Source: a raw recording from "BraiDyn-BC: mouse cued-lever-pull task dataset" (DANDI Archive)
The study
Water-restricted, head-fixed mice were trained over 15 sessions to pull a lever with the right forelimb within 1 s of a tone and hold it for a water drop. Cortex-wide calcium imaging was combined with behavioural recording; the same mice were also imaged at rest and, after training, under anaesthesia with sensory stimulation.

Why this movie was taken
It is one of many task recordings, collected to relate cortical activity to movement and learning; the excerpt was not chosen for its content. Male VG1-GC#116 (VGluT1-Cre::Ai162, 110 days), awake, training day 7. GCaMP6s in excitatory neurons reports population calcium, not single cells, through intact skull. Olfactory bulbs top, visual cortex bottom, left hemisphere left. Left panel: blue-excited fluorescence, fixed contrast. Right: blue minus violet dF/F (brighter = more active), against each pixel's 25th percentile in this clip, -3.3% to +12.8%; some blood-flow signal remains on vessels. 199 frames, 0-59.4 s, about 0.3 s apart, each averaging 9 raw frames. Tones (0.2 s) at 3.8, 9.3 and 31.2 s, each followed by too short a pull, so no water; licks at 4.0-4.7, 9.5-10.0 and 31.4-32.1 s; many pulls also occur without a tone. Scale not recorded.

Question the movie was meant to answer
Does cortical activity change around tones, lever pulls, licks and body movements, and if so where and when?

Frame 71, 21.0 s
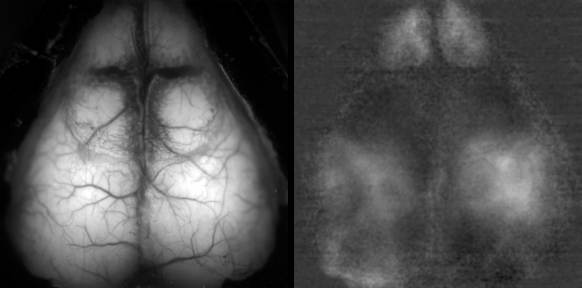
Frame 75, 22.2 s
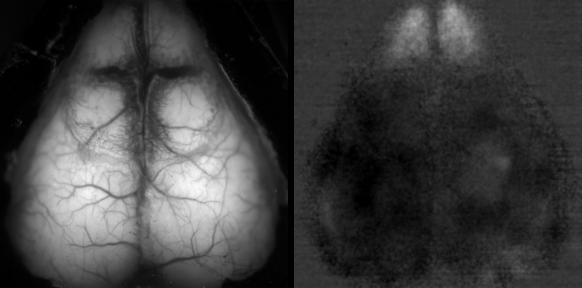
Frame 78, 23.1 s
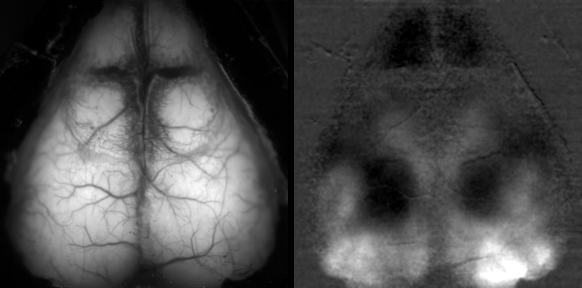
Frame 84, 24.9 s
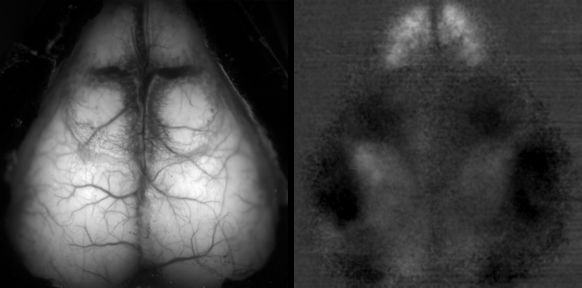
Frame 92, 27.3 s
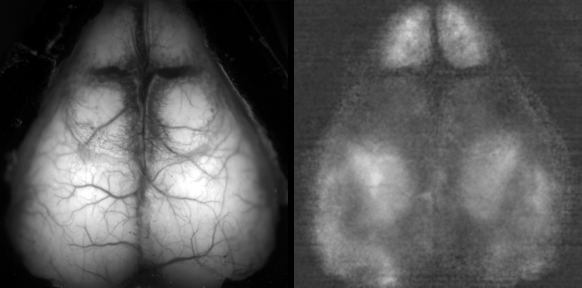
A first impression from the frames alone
Frontal-barrel state coincides with bulb minima, which conflicts with simple whisking plus sniffing. Seen: at 20.1, 45.6 and 57.6 s paired frontal patches and lateral foci are active, limb-trunk cortex is low and the bulbs are below reference; 23.1 s is similar with visual cortex added. Known: exploratory whisking and sniffing are usually coupled in rodents. Inference: if the notes are right that barrel activity means whisking and bulb activity means sniffing, the two should rise together, yet here they oppose. Either this state is not exploratory whisking (for example whisker retraction, preparation or internal drive), or the bulb signal does not report sniffing.

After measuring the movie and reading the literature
Olfactory bulbs dim when frontal-whisker cortex leads limb cortex
In 30 of 31 short episodes in five one-minute movies of three mice, mostly around the start of a lever pull, the olfactory bulbs were dimmer than limb-cortex quiet alone would predict while frontal and probable whisker cortex were bright, but the bulbs often brighten a moment later and no whisker or breathing record was available, so nothing shows that whisking and sniffing come apart.

No whisker or breathing record comes with these movies, so whether whisking and sniffing separate could not be tested. What could be tested is whether bulb and cortex oppose each other, and when.

The noted frames exist. At 20.1 and 57.6 s the bulbs are at the 5th and 8th percentile of their own trace while frontal and lateral cortex are at the 84th-93rd. The match is weaker at 45.6 s and poor at 23.1 s, a mainly visual event. The lateral focus resembles another mouse's whisker-evoked site; calling it barrel cortex is inference. The dip is in the raw blue signal too, though 'below reference' partly reflects the 25th-percentile baseline.

As a general rule the opposition fails. Zero-lag lateral-bulb correlation is +0.11 here and +0.55, +0.30, -0.19 and +0.37 in the other awake movies. High frontal and lateral activity meets a low bulb at chance, 25%.

A narrower statement survives. When frontal and lateral cortex are up and limb cortex is down, chosen without looking at the bulb, the bulb is below limb-matched frames in 30 of 31 episodes in five movies of three mice. Eighteen episodes come from one mouse and one from another; two movies do not pass a shift test alone (p 0.311, 0.172). Twenty-eight of the 31 lie within a second before, or at, a pull, though frame by frame that enrichment is significant only in mouse 116.

The best account is a moment in a quiet-then-move cycle: frontal and lateral cortex rise early, the bulb later. Across 77 pulls the bulb peaks later in 55 and earlier in 18. In the main movie, however, it is later in only 8 of 15, and the lagged correlation is p=0.059 after correction. A lag model reproduces the bulb deficit in mice 125 and 119, about 60% of it in two movies of mouse 116 and none in the third. So delay is a good but incomplete account; selection, nonlinear timing or a breathing pause could supply the rest.

The source paper already reports that nose and forepaws move before the pull and that bulb activity follows pupil dilation. Self-initiated pulls elsewhere have a stereotyped pre-movement phase, and widefield bulb signals decode paw position. The remaining novelty is small: a bulb lower than limb-cortex quiet predicts, seen but unexplained.

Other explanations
1. Whisking or facial preparation with breathing still slow or held, a real dissociation: about 12%. For: bulb below trunk-matched frames in 30/31 episodes, and lag does not explain all of it in mouse 116. Against: no whisker or breathing record; no general opposition.
2. Chance or selection by the limb-cortex-low criterion: about 10%. For: 2 of 5 movies do not pass a shift test (0.311, 0.172), and frontal+lateral highs match bulb lows only at chance in the main movie. Against: trunk matching, 27/27, 24/24, 27/27, 27/27 and 10/10 threshold settings negative.
3. Calcium kinetics or carry-over from the last bout shaping the lag: a contributor to the main account. For: bulb half-rise also trails trunk in 51 of 77 pulls (13 before), but 6 against 6 in the main movie.
4. Imaging, blood-flow or motion artefact: about 3%. Against: raw blue r=0.99, bilateral, flat background. Slight edge residue at 23.1 s.
5. Active suppression of bulb by frontal cortex: about 5%. For: frontal-bulb correlation controlling trunk negative in 5 of 5 (-0.23 to -0.58). Against: a phase difference alone can give this sign.

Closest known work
Nearest: PMC12307678 (opened in parts). Same data set; bulb follows a pupil-like time course around pulls, unlike motor areas. Left as new: the bulb being lower than limb-cortex-matched frames while frontal and lateral cortex are active.
PMC9671502 Mitelut et al. (opened by keyword): self-initiated lever pulls preceded by seconds of stereotyped widefield change, decodable from barrel, limb and motor cortex, with body movement tending to decrease. Same: pre-pull phase. Differs: no bulb result in passages returned.
PMC7179949 LocaNMF (opened by keyword): widefield bulb signals among the best decoders of paw position, attributed to nose movement. Same: bulb carries movement. Differs: no opposition to barrel.
PMC4887653 (opened by keyword): review; whisking and sniffing phase-locked, yet olfaction can occur without sniffing and whisker touch without whisking. No imaging.
PMC7378796 (opened by keyword): bulb neurons lock to single sniffs; too fast for 0.3 s frames.
PMC13738511 (only a short abstract available): rotational modes at rest predict lever pulls; no bulb text seen.

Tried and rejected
General zero-lag opposition: rejected in 5 of 5 (none beyond the null), and insensitive to moving the lateral region. Joint frontal+lateral highs with bulb lows: 25% in main, 7, 10 and 11% in three others, but 55% in mouse 125. A clear bulb lag in the main movie itself: not established (8 of 15 pulls; p=0.059). Lag as a full explanation: insufficient in the three movies of mouse 116. Motion and violet-subtraction artefact: no support.

Data handling: 'below reference' is partly made by the display, since the reference is each pixel's 25th percentile and 25.1% of bulb frames fall below it; ranks and z-scores do not depend on it. Averaging 9 raw frames limits lags to steps of 0.3 s and hides single sniffs and whisks, but would not by itself delay one region. The surface view sums depth through bone. One minute per session is a small excerpt. Regions in other mice were placed by rough shift. Literature searches for bulb-versus-cortex opposition found nothing on point.

